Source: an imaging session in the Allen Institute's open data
# Two of four VIP interneurons came alive when the mouse stopped working and ran

For 45 minutes a mouse sat nearly still, watched pictures and earned water. Four VIP interneurons in its primary visual cortex were mostly quiet. Then the mouse stopped licking and began to run, and two of the four cells became far more active.

Another change had come earlier. VIP cells are known for ramping up when an expected picture fails to appear. Here the one cell with a strong ramp had almost none for the first 25 minutes. The response then reached full size within about ten minutes, while the mouse was still working. In the second half hour, this cell and one other also leaned more towards the same picture. A textbook property of this cell class thus depended on when in the hour it was measured. With four cells in one mouse, this is a case study of what VIP cells can do, and it cannot say how often they do it.

## The circuit and the experiment

VIP cells are inhibitory neurons named for the vasoactive intestinal peptide they make. Other work has shown that they mainly inhibit somatostatin interneurons, which inhibit the excitatory pyramidal cells and also inhibit VIP cells in return. An active VIP cell can therefore loosen a brake on the local circuit. Running recruits most VIP cells, partly through acetylcholine, although simple disinhibition does not explain all that running does to visual cortex (Pakan et al., 2016, eLife). Weak visual stimuli can drive them, while high contrast tends to suppress them (Millman et al., 2020, eLife).

The four cells, called A to D here, lay well apart in layer 2/3, 175 micrometres deep, in a six-month-old female mouse. A few other visible cells were not measured. The four expressed the calcium indicator GCaMP6f and were imaged 31 times a second. A natural picture flashed for a quarter of a second every three quarters of a second, with grey in between. The mouse earned water by licking when the picture changed. It knew the eight pictures from 42 earlier sessions. On 190 occasions a flash was omitted, something it had met in only four earlier sessions. Five minutes of grey screen preceded and followed the hour-long task, and a short film was repeated at the end.

Activity is given as percent brightening of a cell, after removing the glow of the surrounding tissue. The images were dim and most resting light was background, so these percentages understate the true changes, and isolated spikes were probably invisible. A little screen light also reached the detector. It confirmed that pictures and imaging were aligned to within one frame, and it was removed along with the surrounding glow.

## Two cells came alive when the mouse quit

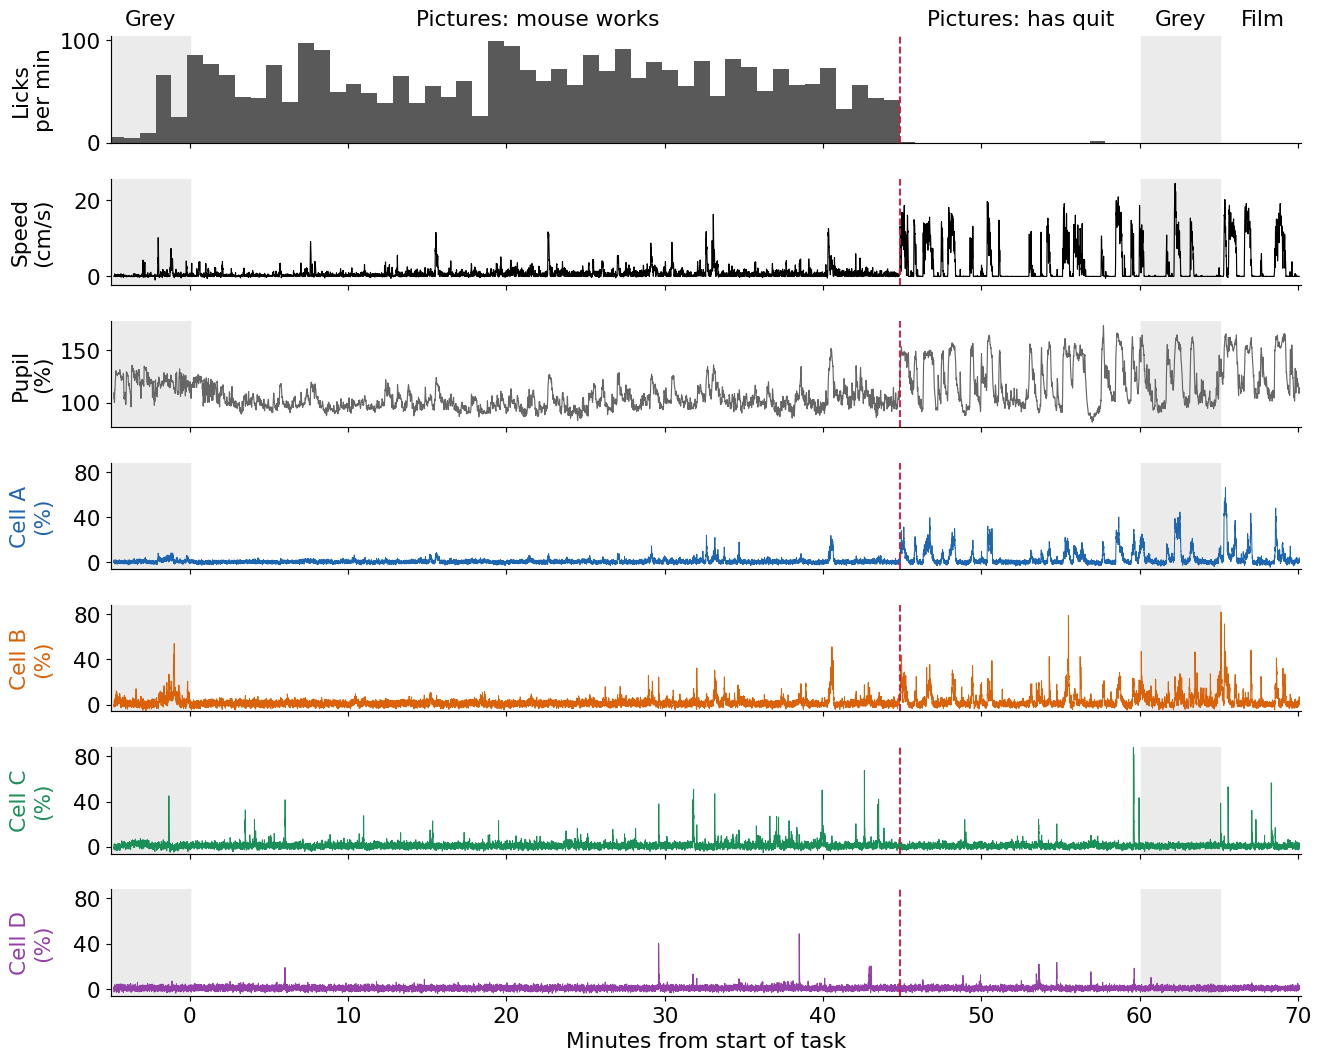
The figure shows the whole session, with a dashed line where the mouse quit. Until then it caught 67 of 110 picture changes (61%), and also licked impulsively at 21% of ordinary repeats. Afterwards it caught none of 89 changes and licked only three times in 15 minutes. It had drunk about half a millilitre and may simply have had enough. Within two seconds of its last regular lick it was running. Time spent above 5 centimetres per second rose from under 2% to 25%, and the pupil widened with every long bout.

Cell A was clearly active, meaning more than 5% above rest, for 2% of the working period and 28% of the period after quitting. Its resting brightness rose by two thirds over the hour, probably as the focus drifted, but allowing for that only lowers the 28% to 25%. Cell B went from 5% to 25%. Cells C and D stayed at 5% or less in both periods, and cell C fired bursts about twice as often during work as in the 15 minutes after.

Quitting itself did not excite the cells. At moments when the mouse was still and its pupil was of ordinary size, cell A averaged 0.5% during work and 0.2% afterwards, and cell B averaged 1.3% and 1.0%. The extra activity came with the running and the arousal that accompanied it. Engagement and arousal are often treated as one thing, but this mouse separated them. It worked with a modest pupil and ignored the task during its most aroused moments. Cells A and B followed running and arousal.

## The response to a missing picture emerged partway through the hour

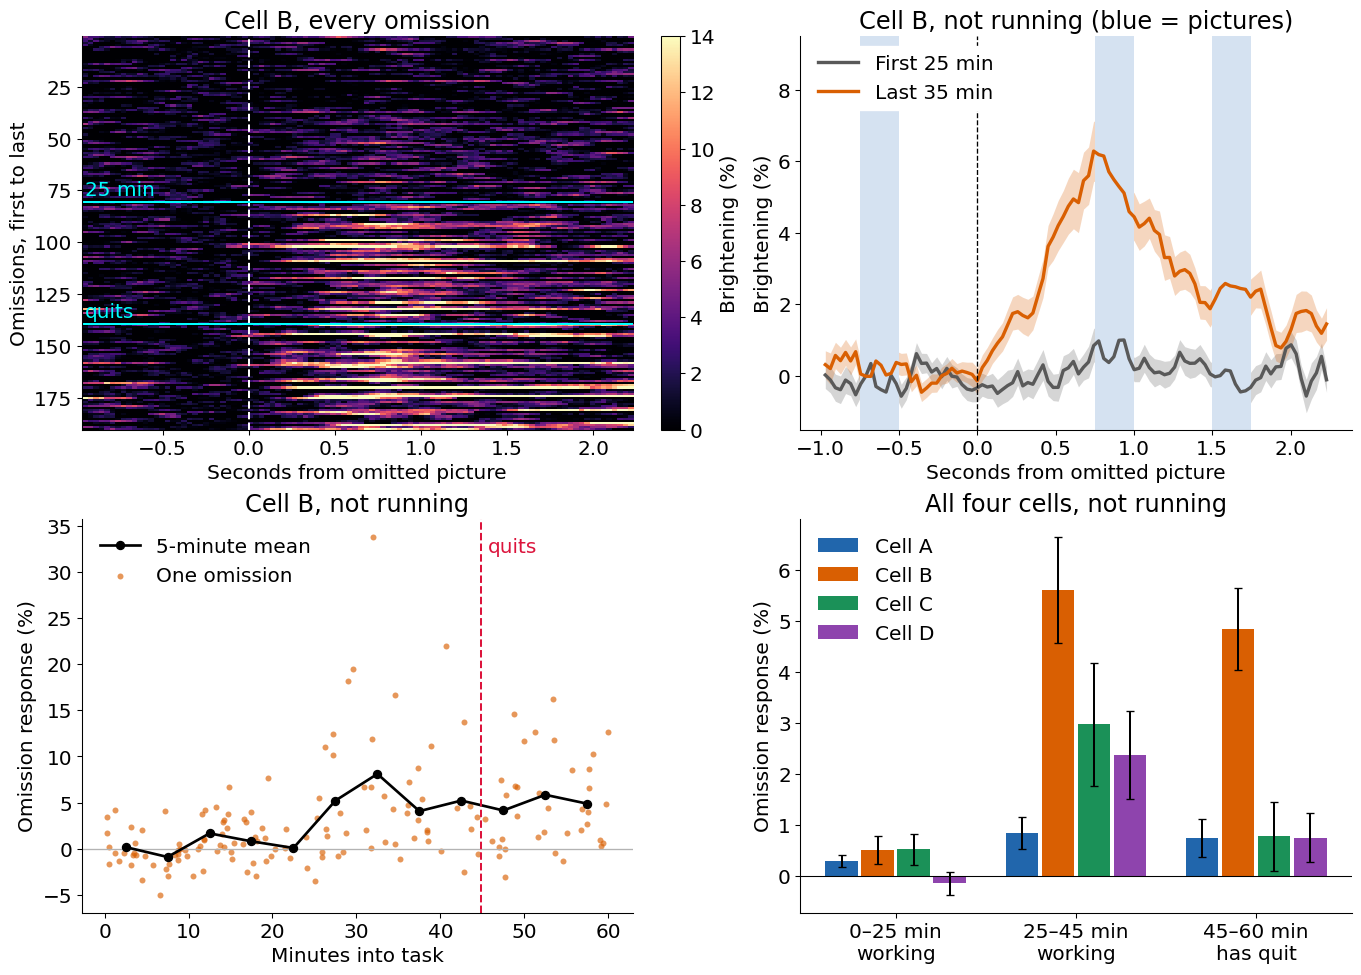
When a flash was omitted, the grey gap lengthened from half a second to a second and a quarter. Late in the session, cell B climbed through this gap, peaked about 0.8 seconds after the missing picture was due, and turned down as the next picture arrived. That shape matches the ramp described in VIP cells of mice viewing familiar pictures (Garrett et al., 2020, eLife). Over all omissions, cell B brightened by 3.6%, measured around the end of the gap. Cell A gave a small response of 0.8%. Cells C and D averaged 1.1% and 0.7%, but a tenth of the omissions supplied essentially all of that.

The surprise is in the order of the trials. With the mouse not running, cell B's response was 0.5% in the first 25 minutes, 5.6% in the next 20 and 4.8% after the mouse quit, with standard errors of 0.3 to 1.0 (the bands and error bars in the figure). Only 2 of 73 omissions gave more than 5% before minute 25, against 33 of 85 afterwards. The dividing line was chosen from the data, where a step near minute 26 fits better than a steady climb. Quitting made no further difference. Running did add to the response: the 14 omissions that caught the mouse moving after it quit gave 12%.

Cell B was not entirely alone. Across the same divide, cell D's response rose from about zero to 2.4% (p = 0.002), and cell C's from 0.5% to 3.0%, though too erratically to be significant. Both averaged 0.8% after the mouse quit. The faint signal in the tissue around cells A, C and D, presumably from VIP branches, followed the same course, at 0.1%, 0.5% and 0.3%.

The growth is hard to explain by movement or pupil size. With the mouse still, not licking, and its pupil within 10% of the usual diameter, cell B's response was 0.5% in the first half hour and 5.6% in the second (24 and 29 omissions, p < 0.001). Nor was the mouse blind to the early gaps. In the first 15 minutes it licked at 45% of the pictures that followed an omission, against 16% of ordinary repeats. The gap was already influencing behaviour when cell B showed no sign of it.

A change in focus is a more serious rival. But cell B dimmed by about a quarter over the hour, mostly before its response appeared, and its noise stayed level. It had also produced a 54% transient on the grey screen before the task began, so it was visible from the start.

The cause is unknown. One guess is that visual inhibition of VIP cells weakens over thousands of flashes, until a cell crosses its firing threshold. Another is that thirst or attention shifts their excitability in a way the pupil does not reveal. The mouse caught 54% of changes before minute 25 and 72% from then until it quit. Time, water drunk and pictures seen all rose together, so this session cannot choose among them.

## The ramp behaved like release from suppression

Cell B did not need a broken rhythm to become active. With the mouse still and pupil size ordinary, it averaged 1.0% during the last stretch of flashing pictures, 3.4% during the minutes of plain grey that followed, and 0.5% during the film. The familiar flashes seem to hold this cell down, and an omission is a brief sample of a blank screen. Yet vision could also excite it. When the film first came on, with the mouse still but its pupil wide, cell B leapt to about 80%, one of its two largest events. Cell C ranked the screens in the opposite order, with 0.8% on grey, 1.5% during flashes and 2.4% during the film.

A signal of surprise might shrink when one omission closely follows another. The ramp showed no sign of this. In the second half hour it was 6.8% when the previous omission had come within six seconds, and 5.9% otherwise, although only a large difference could have been detected. It was similar soon after a picture change and after a longer series of repeats (6.4% and 5.9%). It did not depend detectably on which picture had gone missing, and a larger ramp did not make the mouse more likely to lick at the next picture.

The simplest mechanism is that each picture recruits inhibition, plausibly from somatostatin cells, and that cell B escapes as this inhibition fades. Electrical recordings in the same task fit such a view: firing in visual cortex ramps through an omission with no break at the moment the picture was due (Nitzan and Buzsáki, 2025, Science Advances). Somatostatin cells were not recorded here, and a fixed rhythm cannot fully separate recovery from expectation.

## Running recruited only two of the four, and slowly

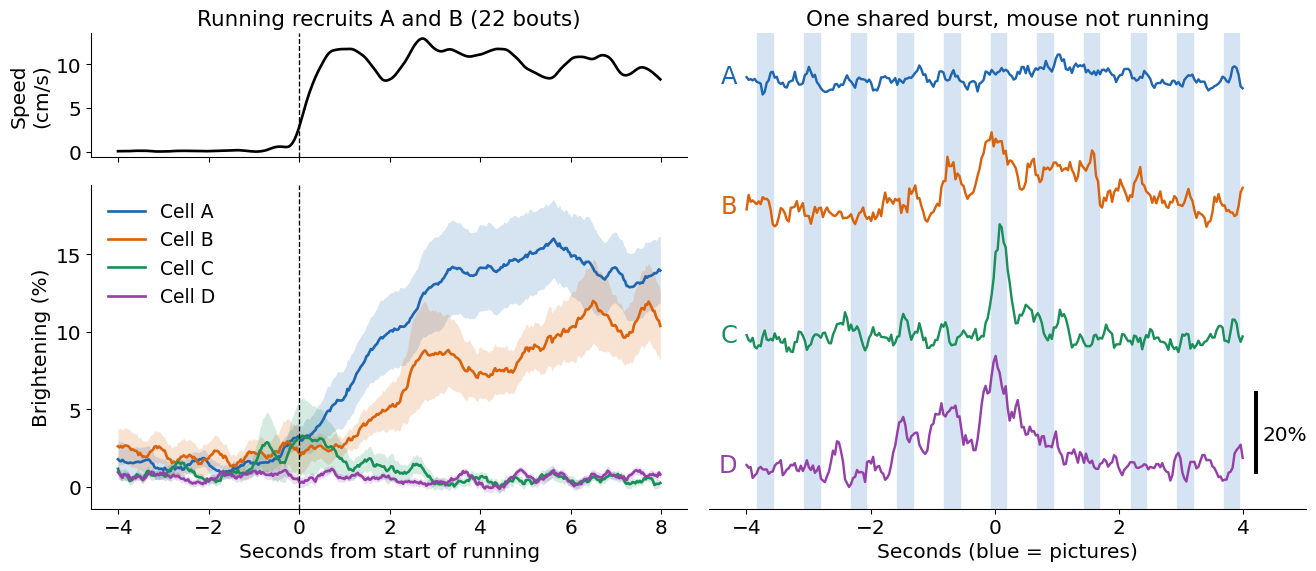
The left side of the figure averages 22 running bouts between quitting and the end of the film. A bout typically lasted 19 seconds. Cell A brightened in 21 of them, by 12% on average. Cell B brightened in 20, by 7%. Cells C and D changed by 0.1% or less on average. The surrounding tissue rose by only about 1%, so the signal belonged to the cell bodies. Cell A was also strongly active when the mouse ran in front of a blank screen.

The cells trailed the movement. Speed reached half its plateau about 0.1 seconds into a bout and the pupil at 0.5 seconds. Cell A took 1.4 seconds (95% interval 0.8 to 2.0), and cell B roughly two, though its timing was poorly determined. Calcium accumulation contributes some of this delay.

On data held out from the fit, running predicted 50% of cell A's second-to-second variance after the mouse quit and 15% of cell B's. Pupil size did as well, at 54% and 19%, and combining the two added almost nothing. Sideways movement of the brain, which accompanies running, predicted 34% and 13% but added nothing once speed was known. Running and pupil moved together too closely to be separated, and the two cells may follow a slow state that both reflect. Acetylcholine is a plausible carrier, since cholinergic axons in cortex stay active through the long dilations that accompany locomotion (Reimer et al., 2016, Nature Communications).

## The other two cells fired rare bursts, often together

Cells C and D spoke in brief bursts, about half a second wide and typically 15% high. Cell C produced 93 in 75 minutes and cell D only 18. Just two of cell C's bursts came during running, where nine were expected by chance (p = 0.014). None of cell D's did, although it had too few for that to be telling. Cell C's bursts also followed the rhythm of the screen. Away from omissions, 40 of 73 peaked within an eighth of a second of picture onset, a window covering a third of the cycle. This suggests that they build at the end of the grey gap and are cut short by the picture.

The bursts were shared. About half of cell D's 18 fell within a second of a burst in cell C, where fewer than one was expected from the flash rhythm and slow changes in rate. Away from omissions, five of 12 still coincided. The right side of the figure shows an example in which cell B joins in. On average, when cell C burst, cells A, B and D rose by 0.9%, 1.9% and 1.6%, more than on neighbouring flashes of the same picture. The surrounding tissue rose by only about half a percent. The cells' different time courses in the example also argue against a common optical artefact.

So the four cells divided over running, yet shared a second, faster influence. This could be a surge of local excitation or a brief lapse in common inhibition. The division may reflect cell subtypes, since most VIP cells are more active during running but one molecular type does the opposite (Bugeon et al., 2022, Nature). The subtypes of these four are unknown.

## Two cells came to favour the same picture

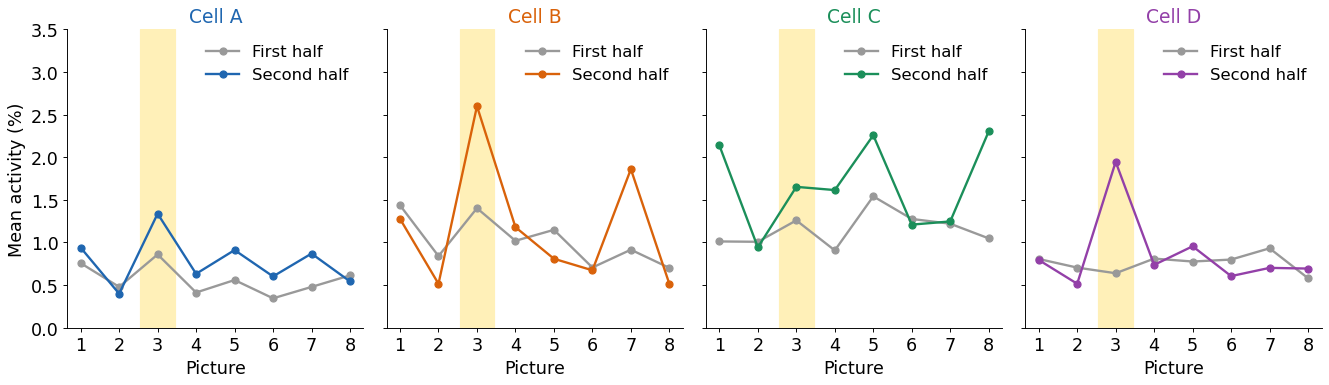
Picture preferences were small, but they agreed. With the mouse not running, cells B and D were both most active during repeats of the picture numbered 3 in the figure. Their activity exceeded that for the other seven by 1.1 and 0.6 percentage points (p < 0.001 against shuffled picture labels), and these leads survived when the mouse was still and its pupil ordinary. Cell A leaned the same way by 0.5 points, but under those conditions its lead shrank to 0.2, level with picture 1. Ten of cell D's 17 bursts during the task came with picture 3, which occupied 11% of the time. Cell C had no reliable preference in its average activity. Leaked screen light does not explain the result, because this picture leaked slightly less than the grey screen did.

The preferences differed in stability. Cell B kept broadly the same profile across the two halves of the task, with a correlation of 0.65, but its lead for picture 3 grew over the four quarters, from 0.4 to 1.0, 1.4 and 1.8 points. Cell D had no preference for it in the first half hour, then showed leads of 0.9 and 1.6 points. Cell A's lead did not grow reliably.

A shared favourite suggests a shared cause. Picture 3 may offer this patch of cortex little contrast and so recruit the least inhibition. That is a guess, as the pictures themselves were not available for inspection. It would, however, link two findings. If visual suppression eased during the hour, activity would surface first where suppression was weakest, during the longest gaps and the mildest picture. Both responses were larger in the second half hour.

## The cells said much about state and almost nothing about the task

On held-out data, with chance at 50%, cell A alone told running from rest with 84% accuracy after the mouse quit, and all four together reached 83%. Cell B alone told an omission from an ordinary flash with 74% accuracy in the second half hour, and adding the other three gained little. In the first 15 minutes, all four together scored 48%.

The events that earned water left little trace. The four cells told a changed picture from a repeat with 51% accuracy. They identified the picture on 15% of flashes, barely above the 12.5% expected by chance. No cell's activity before a change predicted whether the working mouse would catch it.

Reward produced no sizeable excitation either, although it widened the pupil by about 9%. Cell A rose by 0.3% and the others dipped. Cell B's dip of 1 to 2% coincided with a shift of the brain as the mouse drank, so it cannot be trusted as inhibition. This contrasts with mice first learning an auditory task, in which reward activated most VIP cells across the cortex (Szadai et al., 2022, eLife). After so many sessions with the same pictures, water may no longer have been news, though weak responses could have been missed.

## What the session suggests

The measurements show four cells of one genetic class, in one patch of cortex, behaving differently. One tracked running and arousal, one combined that signal with a ramp in the absence of pictures, and two fired rare bursts, almost always when the mouse was not running. The mouse detected changes while all four were mostly quiet, so strong sustained activity in these particular cells was not a condition for doing the task.

A plausible reading is that their output reflects a balance between arousal, which pushes some of them up, and familiar pictures, which hold at least one of them down. In this mouse the balance moved over seconds with each running bout, and apparently also shifted midway through the hour while the mouse kept working. Whether that shift is common, and whether it has anything to do with an animal's approaching decision to stop, would take more mice to establish.

